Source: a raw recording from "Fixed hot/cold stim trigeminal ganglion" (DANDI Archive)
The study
Larval zebrafish were imaged by two-photon microscopy while flowing water was warmed and cooled in a fixed sequence. Imaging targeted the trigeminal ganglion, which holds the head's somatosensory neurons; the archive also names the lateral hypothalamus.

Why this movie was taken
It is one of many recordings, several planes per fish, each with its own run of the sequence; it was not chosen for what it shows. Fish 80, 5 days post fertilisation, nac -/-; Elavl3-H2B:GCaMP6s, plane index 1. The nuclear indicator brightens as calcium rises in neurons. The file name says "vglut", possibly a second label. Single grey panel; neighbouring brain and ganglia may be in the field, and nothing is labelled. 0-1073 s, 198 frames, 13 raw frames (5.4 s) averaged each, so brief events are blurred; 0.434 µm pixels (about 167 µm field), light smoothing, fixed contrast, no motion or bleaching correction. Sideways or depth shifts can mimic activity. Water: about 25 °C at start; 18.9 at 78 s; 25 at 105 s; 30.8 at 173 s; 33.9 at 224 s; about 32 to 322 s; cooled to 18.5 by 414 s, held to 506 s; about 25 at 546-626 s; 32 at 659-737 s; 25.6 at 809 s; about 18 at 927-971 s; 28.5 at 1011 s; 25.5 at 1052 s; 31.2 at 1073 s.

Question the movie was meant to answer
Does nuclear fluorescence in this plane change with warming or cooling, and if so where and when?

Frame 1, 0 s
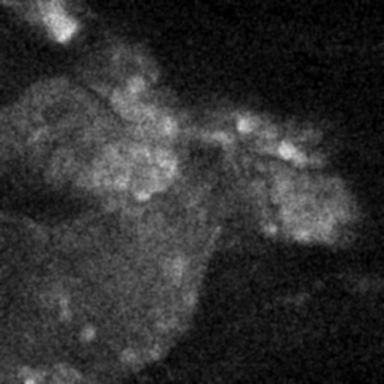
Trigeminal sensory neurons sit in paired ganglia beside the larval hindbrain. Each sends one axon branch to the skin of the head and another into the hindbrain. In other work on fish and mammals, temperature-gated channels, including TRP family members, depolarise subsets of such neurons on warming or cooling. Firing then lets calcium in through voltage-gated channels, and the calcium spreads to the nucleus, where H2B-anchored GCaMP6s reports it slowly, over seconds. The stimulus repeats warm and cold steps, so it asks whether separate cells encode heat, cold or the change itself, and whether they do so reproducibly.

At about 25 °C, before the first cooling, most neurons show low to moderate nuclear signal. They are packed into compact clusters, probably cranial ganglia, including a rounded lobe far out to one side, next to a broad, dimmer mass with a smooth curved edge that is probably brain. A chain of cells joins the clusters, and two of its nuclei or tight groups are much brighter than their neighbours, as is a patch at the field's edge. These cells may be active at rest, but they may simply express more indicator or carry the possible vglut label; one frame cannot tell. This is the baseline for judging later changes.

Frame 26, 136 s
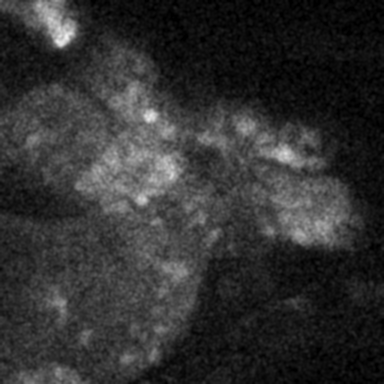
Outer-lobe neurons fire together at 120 s, the largest event so far. At least five of their nuclei jump within one frame, most by two- to threefold, and are near rest again by 125 s. The water was then almost steady near 25 °C, so neither heat nor cold explains it. The head jerked by nearly 2 µm and an inner chain nucleus flashed too, so shared input from a movement, or spontaneous firing, fits better; a depth jerk may add to it.

Chain neurons respond to the first cooling. One inner nucleus, bright at 0 s and faint by 22-33 s, climbs from about 45 s to more than double near 82 s, just after the 18.9 °C trough. Its neighbour, the small cell at the chain's inner end and some neurons above the cluster beside the brain rise with it, and all fade by 103-109 s on rewarming. The lobe stays level meanwhile, so refocusing alone is unlikely. The second bright chain group changes little, which favours strong expression or label there.

One neuron in the cluster beside the brain brightens from 120 s and is prominent at 136 s, while the water slips from 25.3 to 24.1 °C. It is therefore not following warming at that moment; a late response to the rewarming, the 120 s event or spontaneous firing could explain it.

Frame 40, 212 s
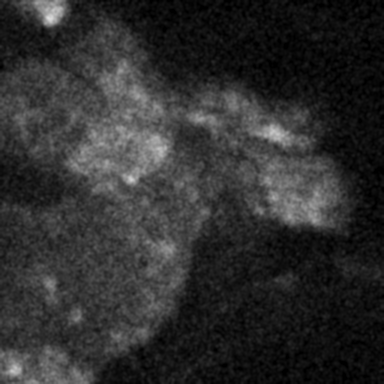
The outer-lobe neurons fire together again at 163 s, as the water passes 30 °C. The same inner nuclei that flashed at 120 s roughly double, the others along the lobe rise less, and all are near rest by 174 s. The head did not jerk this time, and the chain and the cluster beside the brain keep their pattern, which makes a focus change unlikely and calcium entry likely. Warm-gated channels could have driven this burst, but the similar one at 120 s came in almost steady water near 25 °C, and this one ended while the water was still warm. These cells are therefore not reporting steady temperature; shared input from movement or flow, or spontaneous firing, fits both events. The fall within about 11 s is quick for a nuclear indicator, so each burst was probably brief.

The neuron that lit at 136 s stays raised to about 163 s and is lost by 174 s, with the water still near 30 °C, so its response is transient and does not track warmth. At 212 s, near 33 °C, neither cluster is strongly active. The tissue has drifted by almost 9 µm since 174 s, so a nucleus now bright at the field's lower edge may simply have moved into view.

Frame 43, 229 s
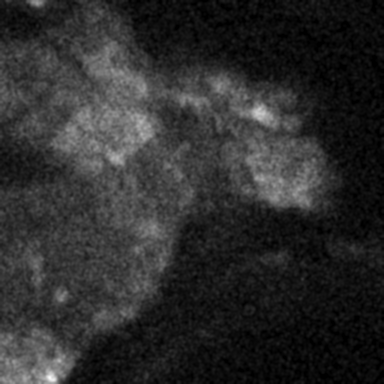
The sensory neurons show no clear new calcium response as the water reaches its first peak, about 34 °C near 224 s. The outer lobe keeps much the same low, patchy nuclear signal, and the cluster beside the brain does not brighten as a whole. This weakly supports the idea that the earlier bursts followed warming itself or were spontaneous, because any heat-sustained firing should be building nuclear calcium by now. The strongly bright chain group also persists, as expected for high expression or label.

What changes is the position of the head: brain, chain and lobe move together by roughly 10 µm, mostly after 218 s, and nuclei look smeared at 223 s. The larva may be straining against its mount, since heat drives swimming in other larval zebrafish work, but thermal expansion of the mount would also fit. The bright nucleus now at the lower edge was carried into view; it is not the one noted there at 212 s.

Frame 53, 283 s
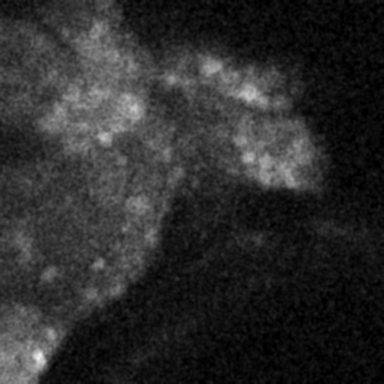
The sensory neurons show no sustained response while the water stays near 32 °C. Nuclei along the inner margin of the outer lobe brighten weakly at 240, 256, 272 and 283 s, each time within a single frame, and the lobe is uniform between. These are the same nuclei that flashed at 120 and 163 s, but the rises are only a fraction as large, and each coincides with a jerk of the head by 1.2-1.7 µm. The jerks may briefly bring the nuclei into focus, or the cells may fire a little when the larva strains against its mount; the movie cannot separate these. Because they punctuate a steady temperature, they do not look like warmth coding.

The inner bright chain nucleus is brighter than at 218 s and peaks at 267 s. It is the cell that brightened at the cold trough, so either its drive is not purely cold or tissue drift has moved it closer to the focal plane. The head creeps by about 10 µm at near-constant temperature, probably from the mount slowly relaxing or the larva shifting, so drift is a serious alternative.

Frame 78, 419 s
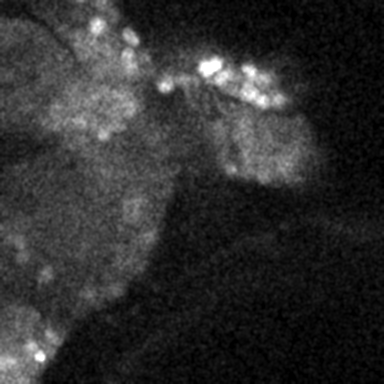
Sensory neurons in the outlying chain give the strongest response so far, and it comes with cooling. One inner nucleus brightens from about 327 s as the water leaves 32 °C, and its neighbours follow by 354-359 s. Near 370 s, at about 24 °C, the rest of the chain steps up, including the small cell at its inner end and separate neurons above the cluster beside the brain. Most are two to five times their resting level by 403-419 s, near 18.5 °C. Cooling probably depolarises these cells and repeated firing loads their nuclei with calcium, although persistence could reflect the slow indicator, so cold and cooling are not yet separable. Teleosts lack TRPM8, the main mammalian cold channel, whereas zebrafish TRPA1 can be gated by both heat and cold in vitro [PMC8857925], so another cold transducer must act here.

The outer lobe joins only briefly: its neurons burst together at 365-370 s and are smooth again by 381 s, while the chain stays bright. The head barely moves, so this is probably firing, perhaps from a shared input that also sharpened the chain's step. In the second chain group one nucleus peaks with the burst and settles, and its neighbour stays bright, so that group is not only strong expression or label.

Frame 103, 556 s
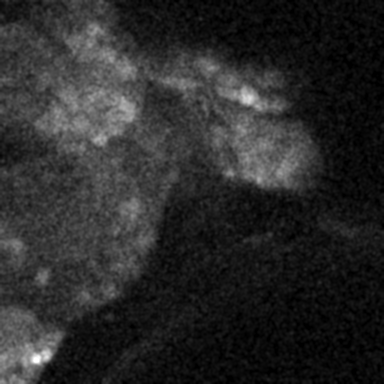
The cold-responsive chain neurons probably adapt: their nuclear calcium falls while the water is still held near 18 °C. The inner end cell and the separate neurons above the cluster beside the brain fade first, mostly by 463 s. The bright inner chain group declines more slowly, remaining clear at 490 s but nearly lost by 534 s, after rewarming has begun. A decline lasting over a minute is long for H2B-GCaMP6s clearance alone, so firing probably continued and weakened. This suggests a strong response to cooling plus a weaker, cell-dependent response to steady cold; channel inactivation or falling excitability could explain the adaptation.

The nuclei also blur and the chain's outline changes, so a slow depth drift, and perhaps bleaching, may account for part of the loss. The outer lobe stays about as bright, which argues against general dimming. One nucleus in the second chain group still stands out at 25 °C, so strong expression or label remains plausible there.

In the tissue that drifted into view past the brain, one nucleus follows a different course: it climbs from about 450 s, peaks near 500 s in steady cold and is lost by about 550 s. It could be a slow cold response or unrelated activity. Rewarming from 18.5 to 25 °C evokes no clear new response in the chain or lobe.

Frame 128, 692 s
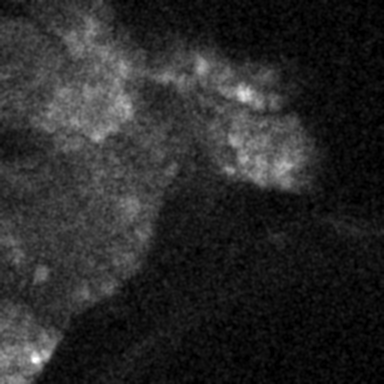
Outer-lobe neurons fire together at 615-621 s, and the chain's inner pair brightens with them. At least five lobe nuclei jump two- to threefold at 615 s, are fading at 621 s and are back to rest by about 630 s. The water had sat near 25 °C for over a minute and the heating ramp had not begun, so warm-gated channels did not start this. The head jerked by about 2 µm in the first frame, so reafferent input from a movement, or touch, fits well; spontaneous firing is also possible, since trigeminal neurons show strong spontaneous calcium peaks in other larval zebrafish work [PMC10423815]. A depth jerk contributes, but the lobe nuclei are still bright at 621 s, after the head has partly returned.

The inner pair fades more slowly, over about 50 s, which suggests longer firing or slower calcium clearance than in the lobe. These are cold-responsive cells, so they are not purely cold-driven. The cell at the chain's inner end does not join.

At 692 s the lobe turns granular again with a small head shift, far more weakly. Neither cluster shows a sustained rise at 32 °C, as in the first warm period. In the tissue past the brain one nucleus is bright from about 570 s, before the ramp, and fades during the warm plateau. The second chain group stays bright throughout, so its resting signal still fits strong expression or label.

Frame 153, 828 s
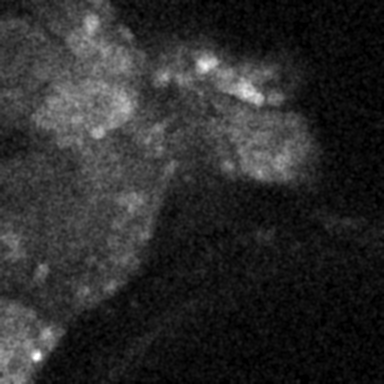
Cooling again activates sensory neurons in the chain. One nucleus of the inner pair, already creeping up during steady 32 °C while the head drifts, rises further from 768 s and peaks near 806 s. A separate neuron above the cluster beside the brain joins by 768-790 s, and the pair's second nucleus, the inner end cell and part of the second chain group brighten more modestly by about 820 s. The water fell from about 30 to 25.6 °C over this time, still well above the cold plateau, so falling temperature by itself appears sufficient for some cells. By 828 s, as the fall slows, the peak is passing. Cold-activated channels or loss of a potassium leak could do this.

Several outer-lobe neurons flash at 784 s and are back to rest by 790 s. The lobe was also granular at 692 and 763 s, but its nuclei were much dimmer, and the head hardly moved at 784 s, so calcium entry is the better reading. Similar bursts have come during warming, during cooling and in steady water near 25 °C, so temperature direction is a poor predictor; input from movement or water flow, or spontaneous firing, fits better.

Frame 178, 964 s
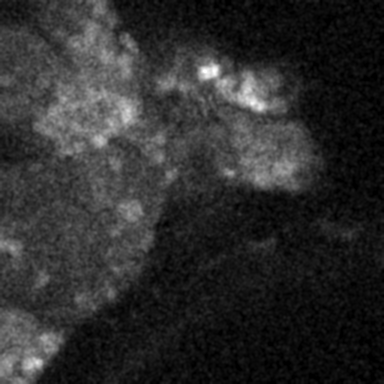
Chain neurons pause and then respond strongly again as cooling resumes toward the second long cold plateau. Most fade between about 844 and 871 s, when the water is falling only slowly, from 25 to 24.4 °C. Once cooling steepens they return: at 888 s, near 22 °C, the inner pair is intense, resolving into two adjacent nuclei, and the second chain group brightens with it. The fade fits cells that report the rate of cooling; the strength of the later response also fits a cold threshold, so both probably matter. The inner pair stays bright to about 948 s, well into steady cold, and has lost about a fifth by 964 s. In the second group one nucleus falls by 920 s while its neighbour stays intense to about 958 s, so adaptation differs even between adjacent cells. The inner end cell and the neurons above the cluster beside the brain rise too, most of them later and less than in the long cooling before.

The outer-lobe neurons burst together at 882-893 s, peaking at 888 s with their nuclei two to three times resting level. The head moves by less than 0.5 µm up to that peak, so refocusing is unlikely to explain it. The chain's step up comes in the same frame, so a shared input may have helped to trigger it. The lobe is smooth again by 899-904 s and shows no sustained cold response.

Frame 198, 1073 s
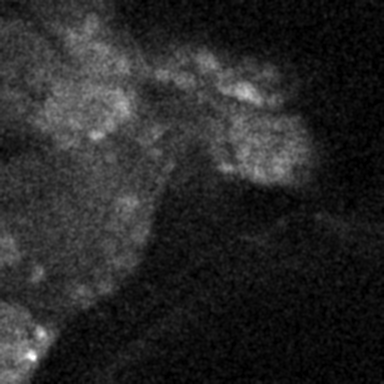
Rewarming switches off the cold-responsive chain neurons. The inner pair, already weakening in steady cold, is clear at 980 s, falls by half by about 991 s and is at rest by 997-1002 s as the water climbs from about 18 toward 28.5 °C. The second group dims too but stays visible. This supports cold-dependent drive that ends as cold-activated channels close or potassium leak recovers. Loss of the strands beneath the chain shows that depth drift contributes.

The outer-lobe neurons then fire together. At 1057 s at least six nuclei are two to three times brighter, while the inner chain pair brightens more modestly; the burst has mostly faded by 1062 s and the lobe is smooth again by 1073 s. The head jerks by nearly 3 µm in the same frame, so a depth jerk may add to the flash, but the same nuclei have flashed equally strongly with the head still, which favours calcium entry. Warming had just begun, so a warming-onset response is possible. But the steeper rewarming before 1011 s evoked no burst, and earlier bursts came during cooling and in steady water near 25 °C, so input from the movement itself, water flow or spontaneous firing is more likely.

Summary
Temperature-gated channels in head sensory neurons are known from other work to turn skin temperature into firing; the resulting calcium slowly brightens nuclear GCaMP6s. Here, cooling gave the strongest lasting response, confined mainly to the outlying chain and separate neurons above the cluster beside the brain. Several of these cells rose near the first trough (60-93 s) and faded by 103-109 s. Most rose again from 327-370 s, reached two to five times rest by 403-425 s, and declined from about 430 s while the water was still cold, which suggests adaptation. They rose modestly at 768-844 s, faded as cooling slowed, returned strongly from 888 s, and were off by about 1000 s on rewarming. Neither cluster showed a sustained response to 32-34 °C. Outer-lobe neurons instead burst together for about 5-15 s at 120, 163, 365-370, 615-621, 784, 882-893 and 1057 s. The head jerked by about 2-3 µm in three of these bursts and hardly moved in the other four, so refocusing does not explain them all, though weaker flickers of the lobe remain uncertain.

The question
The movie answers largely for cold. Nuclear fluorescence rises with cooling in the chain in all three cold periods, far more than in brain tissue beside it, and not as a sustained response in either warm plateau. Another plane of this fish and two other larvae also show cells that brighten in the same cold periods. Some cells rose with falling temperature still near 25-30 °C and stayed bright into steady cold, so cooling rate and cold level probably both count. Warming has no consistent effect here: lobe bursts came in steady water near 25 °C (120, 615 s), during warming (163, 1057 s) and during cooling (365-370, 784, 882-893 s), and the steep rewarming before 1011 s evoked none. In another plane of this fish, under nearly the same sequence, lobe bursts came at different times (about 414-419, 594, 844 and 1040 s), so they are not locked to the stimulus. Drift, saturation of the brightest nuclei and unlabelled anatomy limit certainty. Motion-corrected traces across planes would help.

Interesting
1. Outer-lobe neurons burst together without consistent relation to temperature. I am fairly sure of the firing, unsure of its cause. Movement or flow input would fit a lateral line ganglion; but in other work trigeminal neurons also show strong spontaneous calcium peaks [PMC10423815], so the lobe could be trigeminal. Two bursts (365-370 and 888 s) coincided with a step up in the chain during cooling, which hints at a shared trigger. Tail tracking, flow pulses at constant temperature and ganglion-specific labels would test this.

2. Chain neurons differ in timing: one inner nucleus rises early in each cooling, the end cell and most neurons above the cluster later, and adjacent cells in the second group adapt at different rates. This could reflect different thresholds or adaptation. Teleosts lack TRPM8 [PMC8857925], so the transducer is an open question. Confidence is moderate because of drift. Cooling steps of varied rate and depth, imaged in volume, with TRPA1 mutants among others, would test it.

3. The last cooling recruits much the same chain neurons as the one before, but several, including the end cell and those above the cluster, respond less. They may desensitise or habituate, but the slower, stepped cooling, depth change or bleaching could explain it, so confidence is low. Repeated identical cooling at varied intervals, with a calcium-insensitive nuclear reference, would separate these.

